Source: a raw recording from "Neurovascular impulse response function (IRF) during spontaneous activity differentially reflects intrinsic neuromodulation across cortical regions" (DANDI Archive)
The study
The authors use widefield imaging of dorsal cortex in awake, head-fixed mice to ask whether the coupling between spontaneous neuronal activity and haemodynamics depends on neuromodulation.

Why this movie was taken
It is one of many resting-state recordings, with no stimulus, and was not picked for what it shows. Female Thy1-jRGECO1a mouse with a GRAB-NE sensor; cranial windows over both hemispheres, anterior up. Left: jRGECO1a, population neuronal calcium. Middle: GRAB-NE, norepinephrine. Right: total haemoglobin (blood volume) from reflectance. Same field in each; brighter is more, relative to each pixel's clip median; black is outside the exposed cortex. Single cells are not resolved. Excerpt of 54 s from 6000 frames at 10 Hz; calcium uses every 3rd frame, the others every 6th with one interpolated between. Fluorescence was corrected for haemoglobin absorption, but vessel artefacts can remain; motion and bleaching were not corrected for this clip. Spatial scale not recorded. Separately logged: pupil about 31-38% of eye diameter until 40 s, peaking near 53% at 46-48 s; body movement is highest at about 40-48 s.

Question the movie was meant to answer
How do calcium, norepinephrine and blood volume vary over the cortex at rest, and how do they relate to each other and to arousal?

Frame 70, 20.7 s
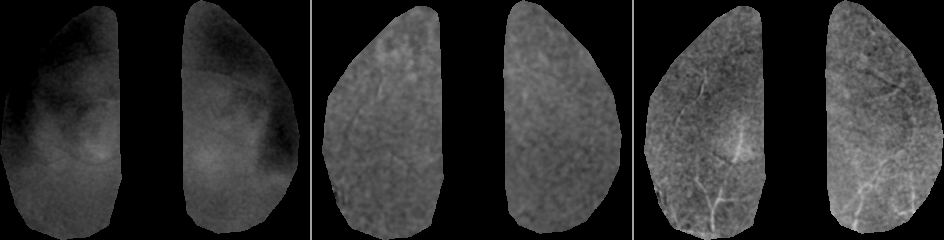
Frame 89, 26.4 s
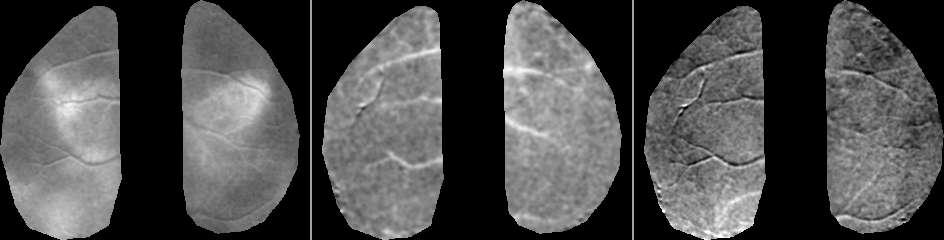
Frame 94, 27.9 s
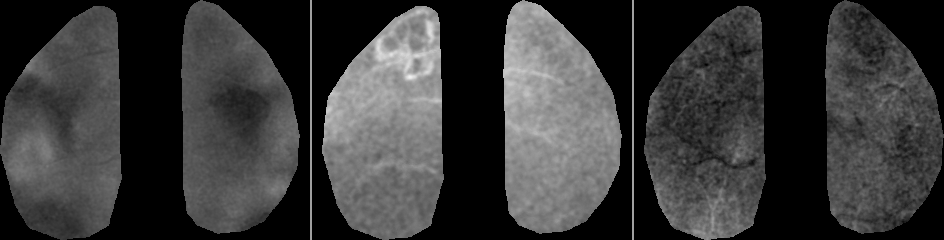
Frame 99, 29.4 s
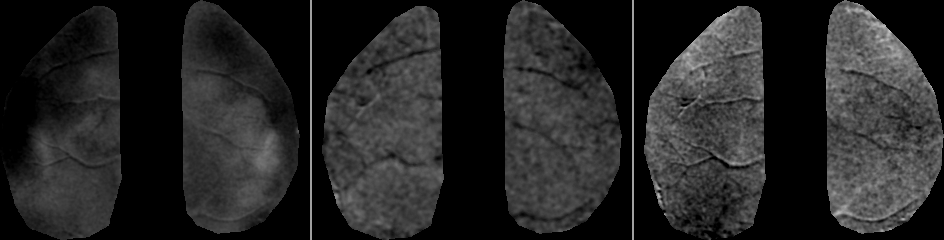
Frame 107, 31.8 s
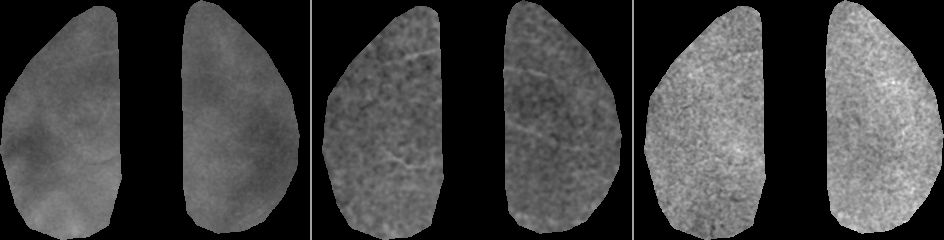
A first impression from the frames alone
What looks like the same surface vessel brightens after one medial burst and darkens after a larger one. Seen: at 19.8-21.6 s a short vertical vessel in the left medial focus is brighter than the filled tissue. At 49.2-54.0 s a line at nearly the same place is darker than the filled tissue. Posterior branching vessels do likewise on a slow scale: the left ones are dark around 0-3 s and bright around 20-25 s; the right ones are bright at 20.7-21.6 s and dark at 49-54 s. This lasts many seconds, unlike the roughly 2 s vessel flicker attributed to breathing. Inference: these may be veins. After large hyperaemia, oxygen-rich venous blood could read as low total haemoglobin if the two-wavelength calculation fails in thick vessels, or veins could truly narrow or lose red cells. Either way, the vessel signal is not simply tissue blood volume.

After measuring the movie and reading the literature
Brain surface veins brighten, then darken, in one clip
In one 54-second recording of a resting mouse, all four groups of vein-like surface vessels measured had more haemoglobin signal than the tissue beside them at 20-22 s and less at 49-54 s, while artery-like vessels did not darken; why is untested, and it was not seen again in a second clip of the same mouse.

Two things stand first. The wavelengths, baseline oxygenation and vessel diameters needed to say what these vessels are, and why they change, are not in the movie. And the one replicate in which the same vessels could be followed does not show darkening after an artery dilation.

What is seen is secure. Four groups of vein-like surface vessels, in both hemispheres, are brighter in total haemoglobin than neighbouring tissue at 20-22 s and darker at 49-54 s. With masks drawn only from the bright window, 4 of 4 reverse, from +0.45 to +0.78 µM down to -0.29 to -0.89 µM; the right anterior group is weakest and has no displaced-mask control. Bright and dark lines align best at zero offset in 4 of 4. Displaced masks do not reach the values of the other three. The profile change is symmetric, so it is not sideways motion, and artery-like vessels stay near baseline.

Could the handling of the data have made it? Subtracting the clip median sets where zero lies, so 'bright' and 'dark' are relative, but it cannot create a change of 0.7-1.6 µM between windows. Smoothing and frame interpolation are too local to do so. The excerpt does matter: it ends while the veins are still dark, so recovery is unknown. The conversion of reflectance to haemoglobin could contribute and is untested.

Vein identity is inferred. Before 40 s, 3 of 3 groups lag whole-field haemoglobin by 2.4-3.0 s and 2 of 2 artery groups do not lag, but in the same-mouse clip the lag is significant in 0 of 3.

The first reader's timing needs correcting. The veins brighten from about 9-12 s, before the 18 s medial burst, and their contrast falls through zero at 43.5-47.4 s, during the movement bout. The fall includes veins far from the medial focus. It coincides with arousal once; a cause is not shown. In the same-mouse clip the veins are bright around early movement.

A real loss of venous haemoglobin is the best single explanation at 0.45. Oxygenation crosstalk, at 0.3, remains open because its sign depends on coefficients and pathlengths I could only approximate.

The nearest paper opened, PMC11931294, reports a fast haemoglobin fall in large veins at locomotion onset. What would be new is only the late, lasting timing, from one event. The source paper was not found. The conclusion I keep is narrow: in this clip, vein-like pixels do not track the haemoglobin of the tissue beside them.

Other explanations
(1) Oxygenation crosstalk in thick veins (the first reader's idea), 0.3; untested. A related system from the literature uses 525 and 625 nm with fixed pathlengths; that this clip used both is inferred, as the record passages seen list 470, 525 and 565 nm. In a toy calculation with recalled, approximate coefficients, a 10 µM oxygen swap at constant HbT gives -1.0 to +2.4 µM, of either sign. With 525 nm saturating in the vein and HbR above HbO at 525 it is positive, the wrong sign; with the third coefficient set it is negative and could produce the effect.
(2) Vein saturates optically while tissue fills, 0.1 as main cause. It may add in the left focus, where tissue is +0.61. Against: right posterior veins fall below their own median beside tissue that is also low, and lag-zero correlation before 40 s is -0.17 to +0.13.
(3) Slow drift or processing of the source maps, 0.1: contrast falls steadily to the end of the clip, and the raw reflectance was not available. It would have to be vein-specific.
(4) In-plane motion or two neighbouring vessels, 0.03.
(5) Focus change, 0.04: arteries should darken too and do not in 2 of 2 groups.
(6) Dural rather than pial veins, about 0.2, overlapping with the main explanation: dural vessels are reported to constrict in locomotion. Not testable here.

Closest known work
PMC11931294 (Eyre 2025; opened in part) is nearest. Same: awake mice, widefield spectroscopy, HbT decrease in large surface veins with movement while arteries only rise; meningeal veins stay below baseline. Differs: their fall is early (fast, at locomotion onset, then overshooting in draining veins), averaged over 2343 events with four wavelengths; here it develops about 4-7 s into a movement bout and lasts to the end of the clip, once. Left as new: only the late, lasting timing, from one event.
PMC4181491 (abstract only, not opened): most dural vessels constrict during locomotion in awake mice.
PMC11177117 (opened by find only): 525/625 nm imaging with fixed-pathlength haemoglobin equations; the passages read do not test veins.

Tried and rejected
Tracing of the right posterior vein failed; replaced by map alignment. Masks from the dark window favoured the result; replaced by bright-window masks, which gave smaller dark values in all four groups. The search for dark vessels in other mice was circular and mostly picked spots and motion edges. Full-clip correlations with pupil (down to -0.90) rest on one slow event and are not used. GRAB and calcium vessel contrast correlate weakly with HbT contrast (0.22, 0.20) and do not help.

